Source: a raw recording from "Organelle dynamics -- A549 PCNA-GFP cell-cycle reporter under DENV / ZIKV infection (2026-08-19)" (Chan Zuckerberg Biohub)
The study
An imaging collection of live A549 human lung adenocarcinoma cells whose own PCNA is tagged with GFP, as a reporter of DNA replication foci and so of S phase. Cells were left uninfected (well B2) or infected at MOI 5 with Dengue virus (B3) or Zika virus (B4), 25 fields per condition, and imaged on a correlative label-free and light-sheet microscope.

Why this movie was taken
It is one field of the Zika condition, recorded as part of the set and not chosen for any event. Left panel: PCNA-GFP in white, an archive projection that may not span the full cell depth, reduced in size, gamma 0.55; the brightest parts can saturate. Right panel: label-free phase of the same field, one plane. 67 frames, 30 min apart, from 5 h to 38 h after infection; 0.227 µm per pixel; no clock or scale bar is visible in the frames supplied. Virus was added before filming began. No channel shows which cells are infected, and bleaching, drift and focus are uncorrected. Contrast is fixed across the listed movies; fields of one well may overlap.

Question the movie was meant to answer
How do the PCNA signal, cell-cycle state and cell appearance behave over time in a Zika-exposed culture, and does this differ from the uninfected and Dengue conditions?

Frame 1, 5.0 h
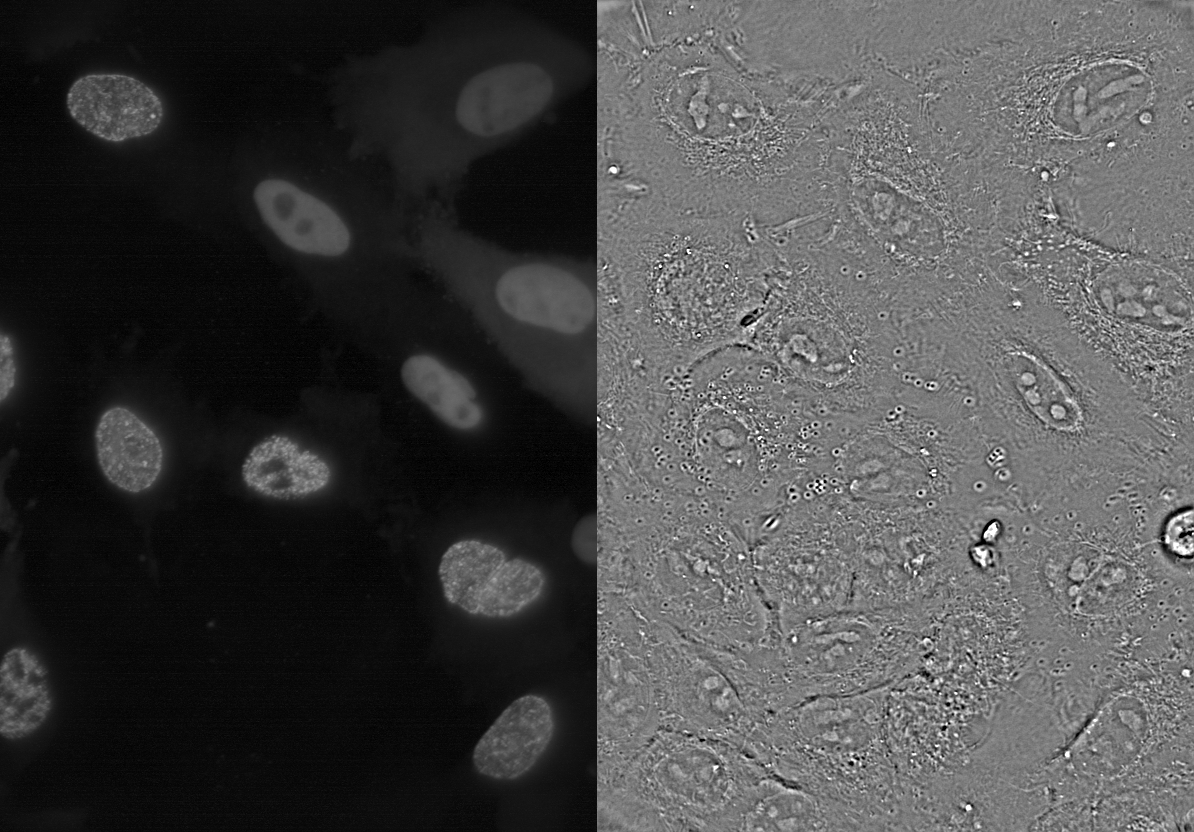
These A549 cells carry GFP on their own PCNA, the ring-shaped clamp that holds DNA polymerase on its template. Outside S phase PCNA is mostly diffuse in the nucleus; during S phase it gathers at replication sites, whose pattern shifts from many fine foci to fewer, larger ones late. Zika replicates its RNA on ER membranes in the cytoplasm, so PCNA does not report the virus itself; the experiment asks whether infection alters host replication, division or survival.

At 5 h the culture is asynchronous. Roughly seven nuclear bodies are packed with foci around dark nucleoli, placing them in S phase, probably early to mid. The deeply grooved one toward the lower right may be two overlapping nuclei. Others hold smooth PCNA, consistent with G1 or G2, which one frame cannot separate. Two large cells at the right also show cytoplasmic PCNA-GFP, perhaps from differing expression or cycle stage.

Phase reveals several additional nuclei without detectable PCNA-GFP, probably untagged or low-expressing cells, so the reporter samples only part of the population. Most cells are flat and spread, with prominent nucleoli and granular perinuclear cytoplasm; one at the right edge is rounded, either mitotic or dying. Nothing yet identifies infected cells, and droplets in some cells could predate infection.

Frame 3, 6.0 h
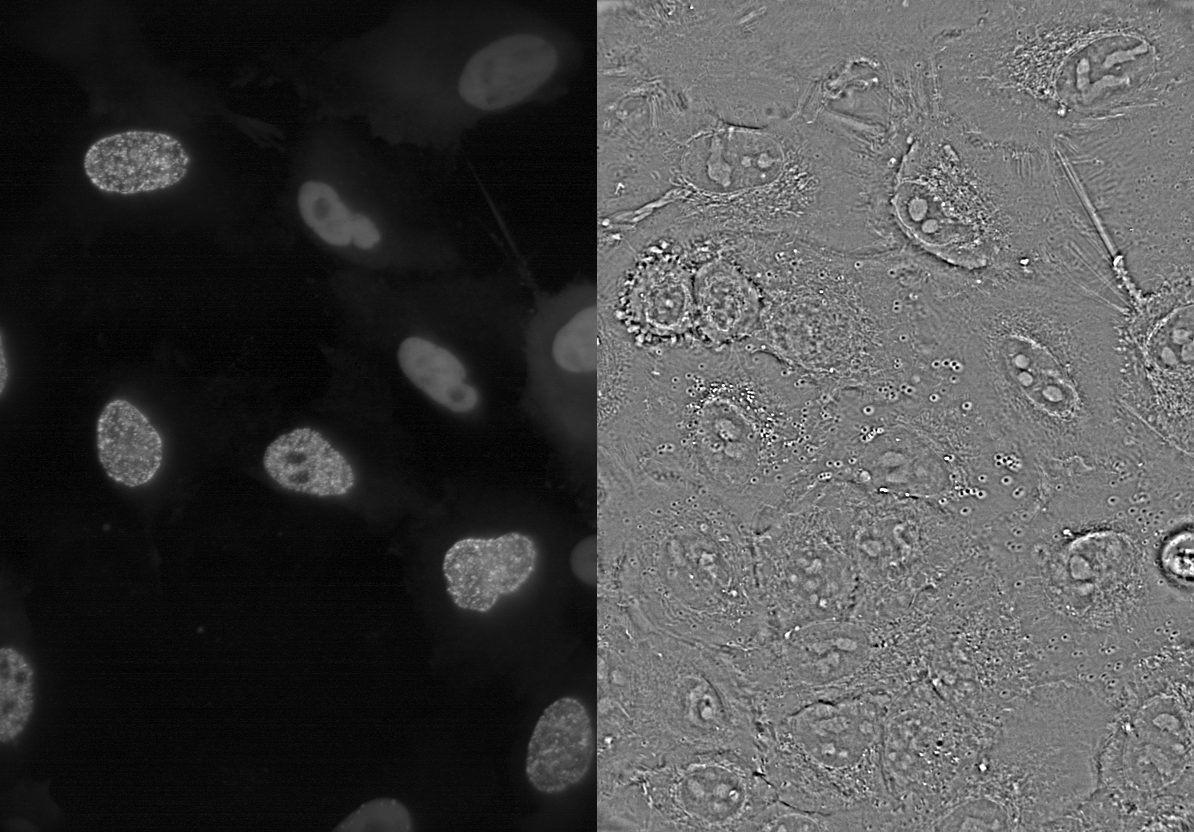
The culture is still dividing at 6 h: beside the upper-left S-phase cell, a cell without detectable PCNA-GFP rounded up by 5.5 h and is now two small, adjoining daughters. Their blebbed margins fit the cortical activity common as cells leave mitosis and respread. The cell was already losing clear nucleoli at 5 h, probably on mitotic entry. Whether it was infected is unknown, so this shows only that Zika exposure has not blocked all division.

Replication continues in the labelled cells. In the upper-left nucleus and the oval one at mid-left, PCNA foci have become more distinct, including at the nuclear rim, suggesting progress toward mid S, though focus could contribute.

One smooth-PCNA nucleus has become bilobed as its cell drew into a compact, crescent-edged shape. This is probably squeezing by the moving cell, not division, since the lobes stay joined. The upper-right cell, pulling away, trails a thin retraction fibre. The rounded cell at the edge remains unresolved.

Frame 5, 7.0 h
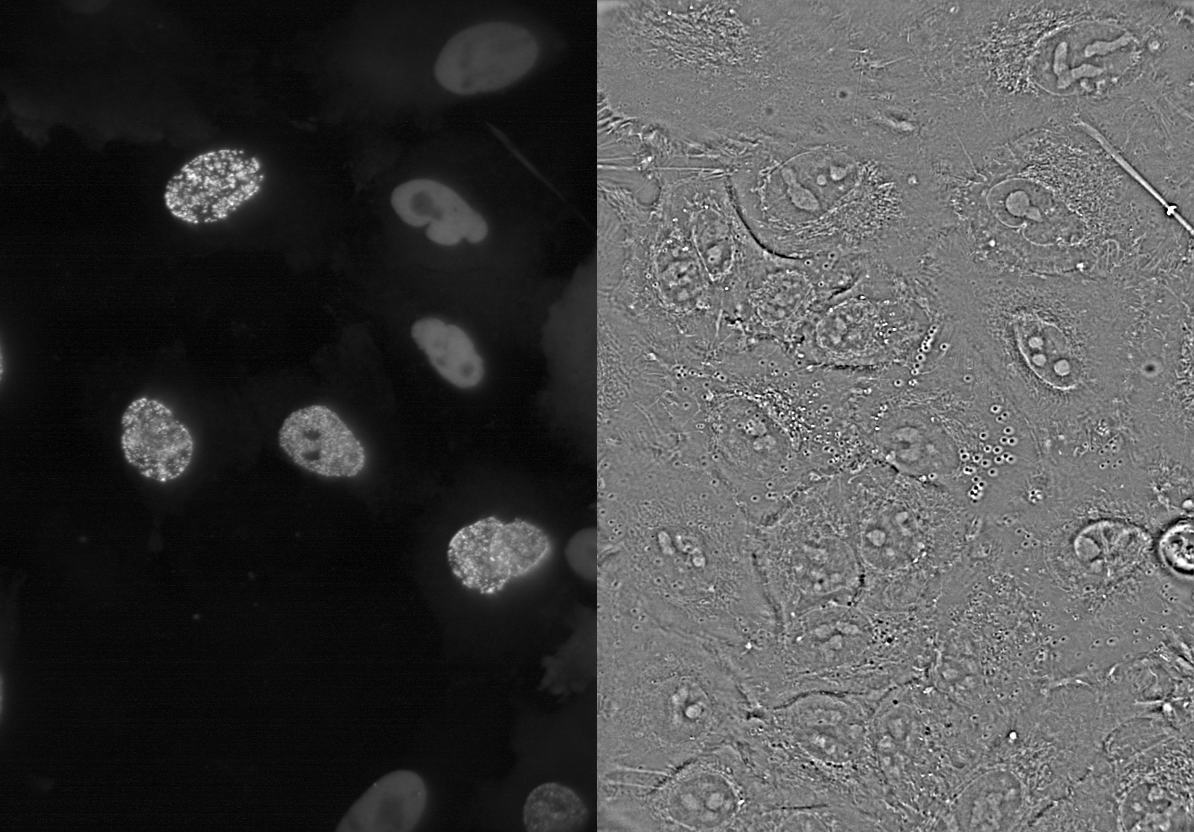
A second division has now run through beside the first. The cell next to the earlier daughters, whose nucleoli were already indistinct at 6 h, rounded up by 6.5 h and by 7 h has been replaced by two small neighbouring cells with nuclei, so mitosis and early respreading took about an hour. The first daughters have lost their blebs, flattened and regained visible nucleoli, as expected on entering G1. All these cells lack detectable PCNA-GFP, and their infection status remains unknown.

In the upper-left nucleus, PCNA has steadily gathered into fewer, coarser, brighter foci separated by dark nucleoplasm, supporting progress into mid or late S. The mid-left nucleus shows a similar but weaker shift, with larger foci at its rim. Its oval neighbour keeps fine foci, probably earlier in S.

The smooth bilobed nucleus has broadened as its cell respread, still notched but joined, which favours mechanical deformation. The right-edge cell has stayed rounded for two hours, making routine mitosis less likely than delayed mitosis or dying.

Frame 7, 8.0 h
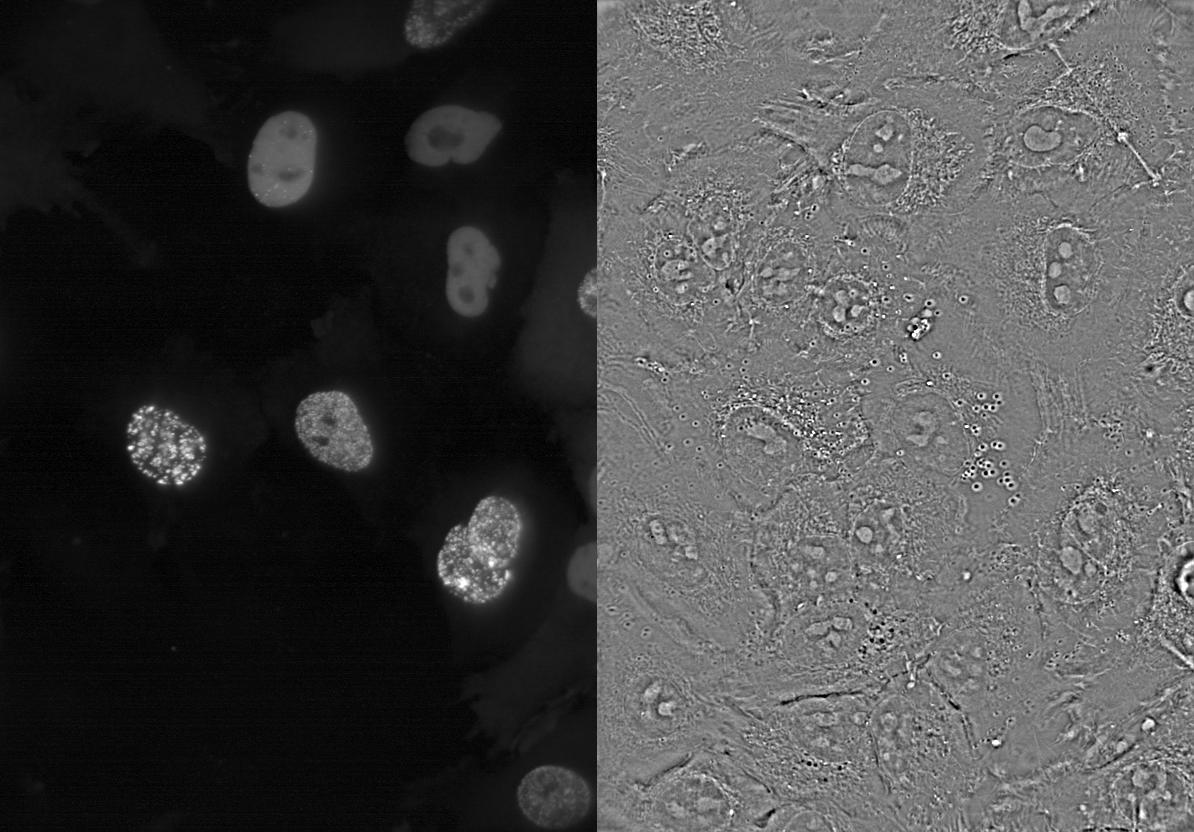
The upper-left cell has finished replicating its DNA and entered G2. Its PCNA was in its coarsest, brightest clusters at 7.5 h; by 8 h it is nearly uniform, with only a few pinpoint foci left. The last replication sites have closed and most clamps have been unloaded into the nucleoplasm, within about 30 minutes. The same elongated nucleolus in phase confirms it is the same cell.

Elsewhere the opposite transition occurs. At the top right, a smooth nucleus became mottled at 7.5 h and is speckled with foci by 8 h. The large right-hand cell with cytoplasmic PCNA, smooth at 6 h before its nucleus slipped to the field edge, also shows foci there by 8 h. Both were therefore probably in G1 and have entered S. The mid-left nucleus has reached the coarse late-S pattern, while its oval neighbour keeps fine foci.

The lobed S-phase body now shows two sharply bounded parts, so it is probably two nuclei; the lower has coarser foci. The second daughters have flattened and regained nucleoli. The edge cell, still rounded after three hours, is increasingly unlikely to be in normal mitosis. Zika exposure has not stopped S-phase entry or completion in these cells, though their infection is unverified.

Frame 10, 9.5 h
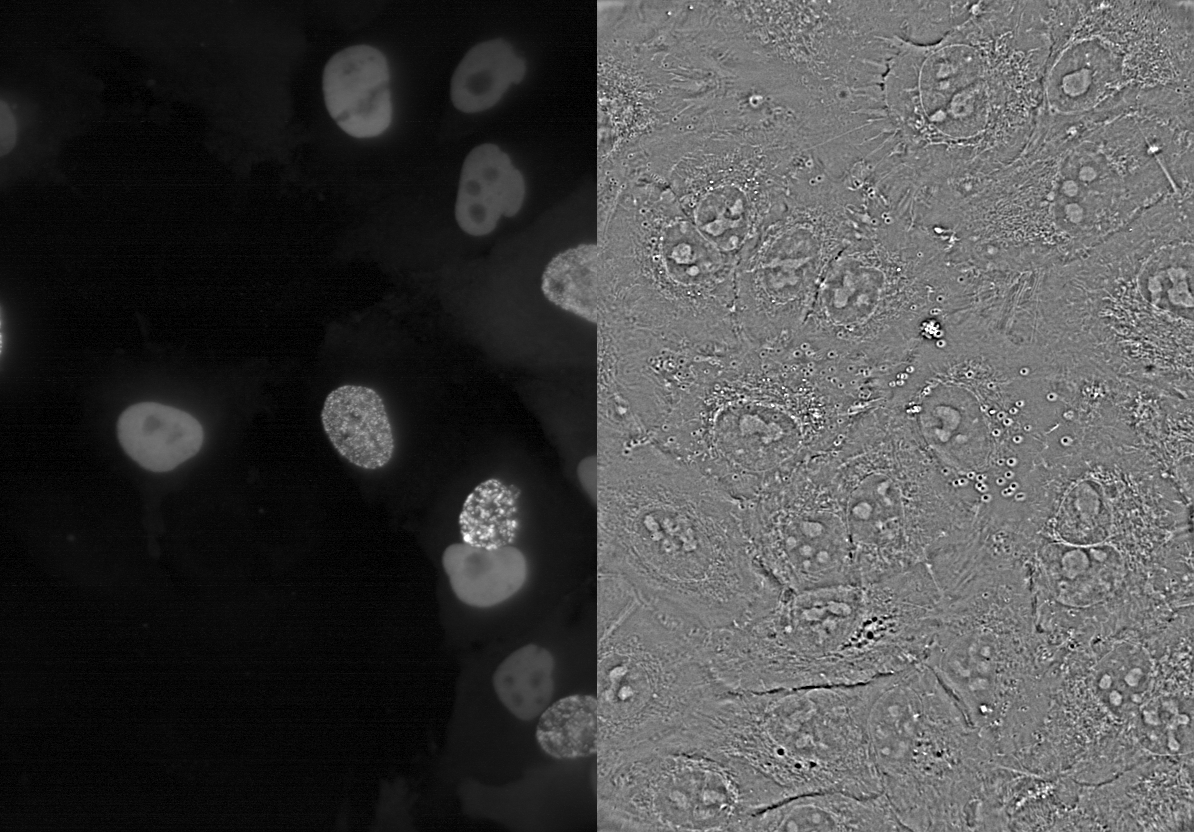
Two more nuclei have finished replicating their DNA. The mid-left nucleus went from coarse late-S clusters to a few large foci over a diffuse background within half an hour. It was almost smooth by 9 h, so its last sites, probably heterochromatin, closed and released their clamps within about an hour. The upper-left nucleus has lost its remaining pinpoints, confirming G2.

The lobed S-phase body is clearly two nuclei: the lower became diffuse by 9 h, with only scattered pinpoints, while the upper still replicates, its foci coarsening. The boundary between them follows their touching envelopes, and granular cytoplasm surrounds both, so they probably lie in one binucleate cell, though two touching cells are not excluded. Nuclei sharing cytoplasm usually replicate close together, so a lag between them would be unusual.

The oval nucleus is only now showing more distinct foci, and the lower-right one also looks more strongly punctate; both are progressing through S. The smooth bilobed nucleus has not entered S. The rounded edge cell is no longer identifiable, leaving its fate unknown. Replication is still running to completion in this Zika-exposed field.

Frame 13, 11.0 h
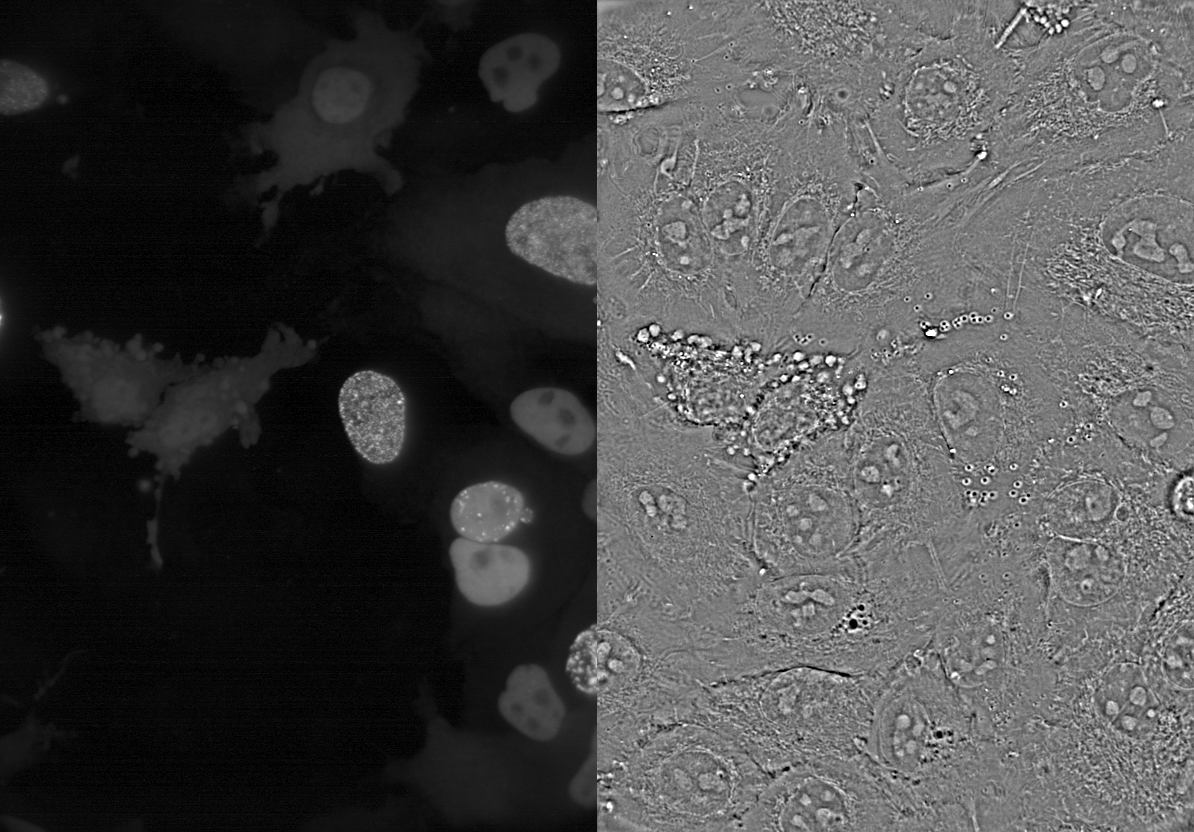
Two PCNA-GFP cells have gone from smooth nuclei into mitosis, the first labelled divisions here. The mid-left cell had lost its nucleoli by 10 h, a sign of mitotic entry. By 10.5 h it was cleaving, with PCNA throughout its cytoplasm because the nuclear envelope had broken down. At 11 h it is two blebbing daughters, respreading while faint nuclei begin to regain PCNA. Its last foci went around 9 h, so G2 took about one to one and a half hours, not far below the roughly two hours reported for HeLa cells (PMC3447815). Zika exposure imposed no lasting G2 arrest on this cell.

The upper cell is the one that left S phase at 8 h: about two hours later it contracted and dispersed its PCNA. One small nucleus has since reformed and is importing PCNA; its sister is probably the blebbing cell at the upper edge, though that is not certain.

The upper nucleus of the touching pair kept coarse late-S foci until 10.5 h, then became largely diffuse with a few remaining spots: the same abrupt completion seen earlier, about two hours after its partner. The lower-right nucleus now shows coarse late-S clusters, and the oval one has brighter rim foci. Infection in these cells remains unverified.

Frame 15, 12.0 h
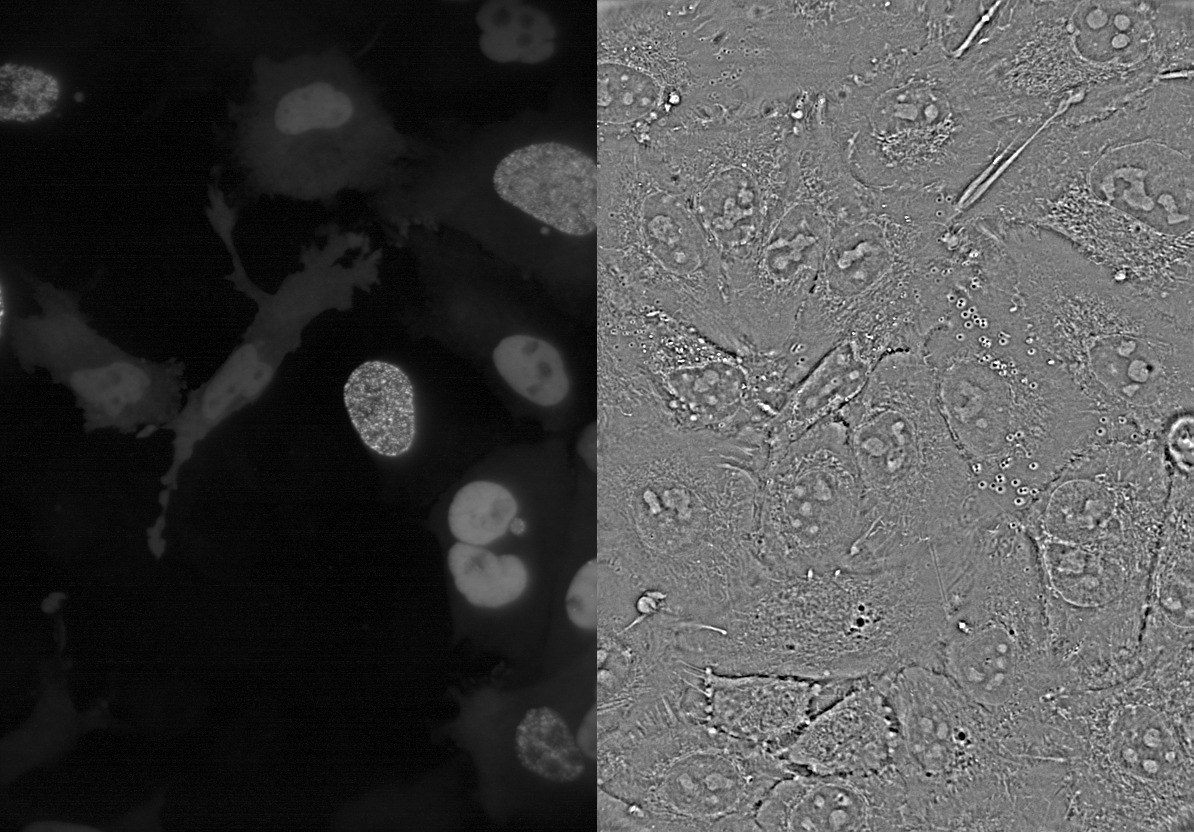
The newborn cells are entering G1 and rebuilding their nuclei. The mid-left daughters stop blebbing, flatten and pull apart by 12 h. Each now has a clear nucleus with dark nucleoli and PCNA above its cytoplasmic level, so import is well under way. One stretches out a branched leading edge while trailing a thin tail. The upper daughter's nucleus has enlarged into an oval.

Meanwhile, a smooth nucleus at the lower right became mottled by 11.5 h and holds distinct foci by 12 h, so it was probably in G1 and has started S. The upper nucleus of the touching pair lost its last spots within 30 minutes, so both are now past replication, with a small PCNA-positive micronucleus beside them. One cell outline encloses all three, supporting a single binucleate cell. The oval nucleus keeps dense foci, and the upper-left edge nucleus has coarser ones.

Near the bottom, a cell without detectable PCNA-GFP lost its nucleoli at 11.5 h and is replaced by two angular neighbours, probably another division. S-phase entry, completion and division thus continue at 12 h, though infection remains unverified.

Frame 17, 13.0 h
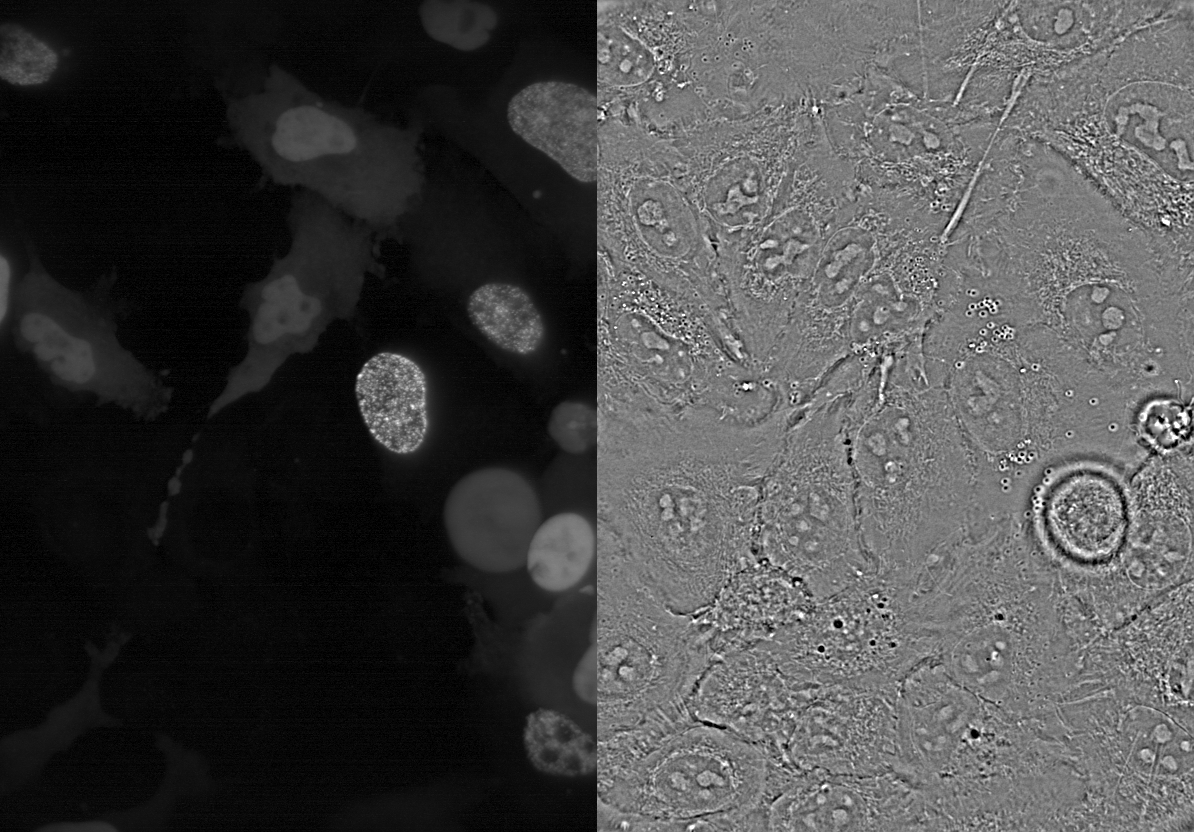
The binucleate cell has entered mitosis as one unit. Both nuclei and the adjacent micronucleus gave way to a single contracting cell by 12.5 h, with PCNA released throughout it except along a crooked central band, probably the condensed chromosomes of both nuclei, which exclude it. By 13 h it is a sphere that has not cleaved, and no plate is resolved. Its nuclei completed replication roughly two hours apart yet entered mitosis together. Two chromosome sets and probably extra centrosomes in one cell may set up an abnormal division.

The smooth nucleus above it, still even at 12.5 h, is filled with fine foci by 13 h, so this probable G1 cell has entered S. Below centre, a droplet-bearing cell with almost no PCNA-GFP rounded on retraction fibres at 12.5 h and has already respread as probable daughters.

The mid-left daughters keep spreading; one's trailing tail has thinned into beads. A small rounded cell at the right edge has become lumpy, perhaps dying, but cannot be linked to infection.

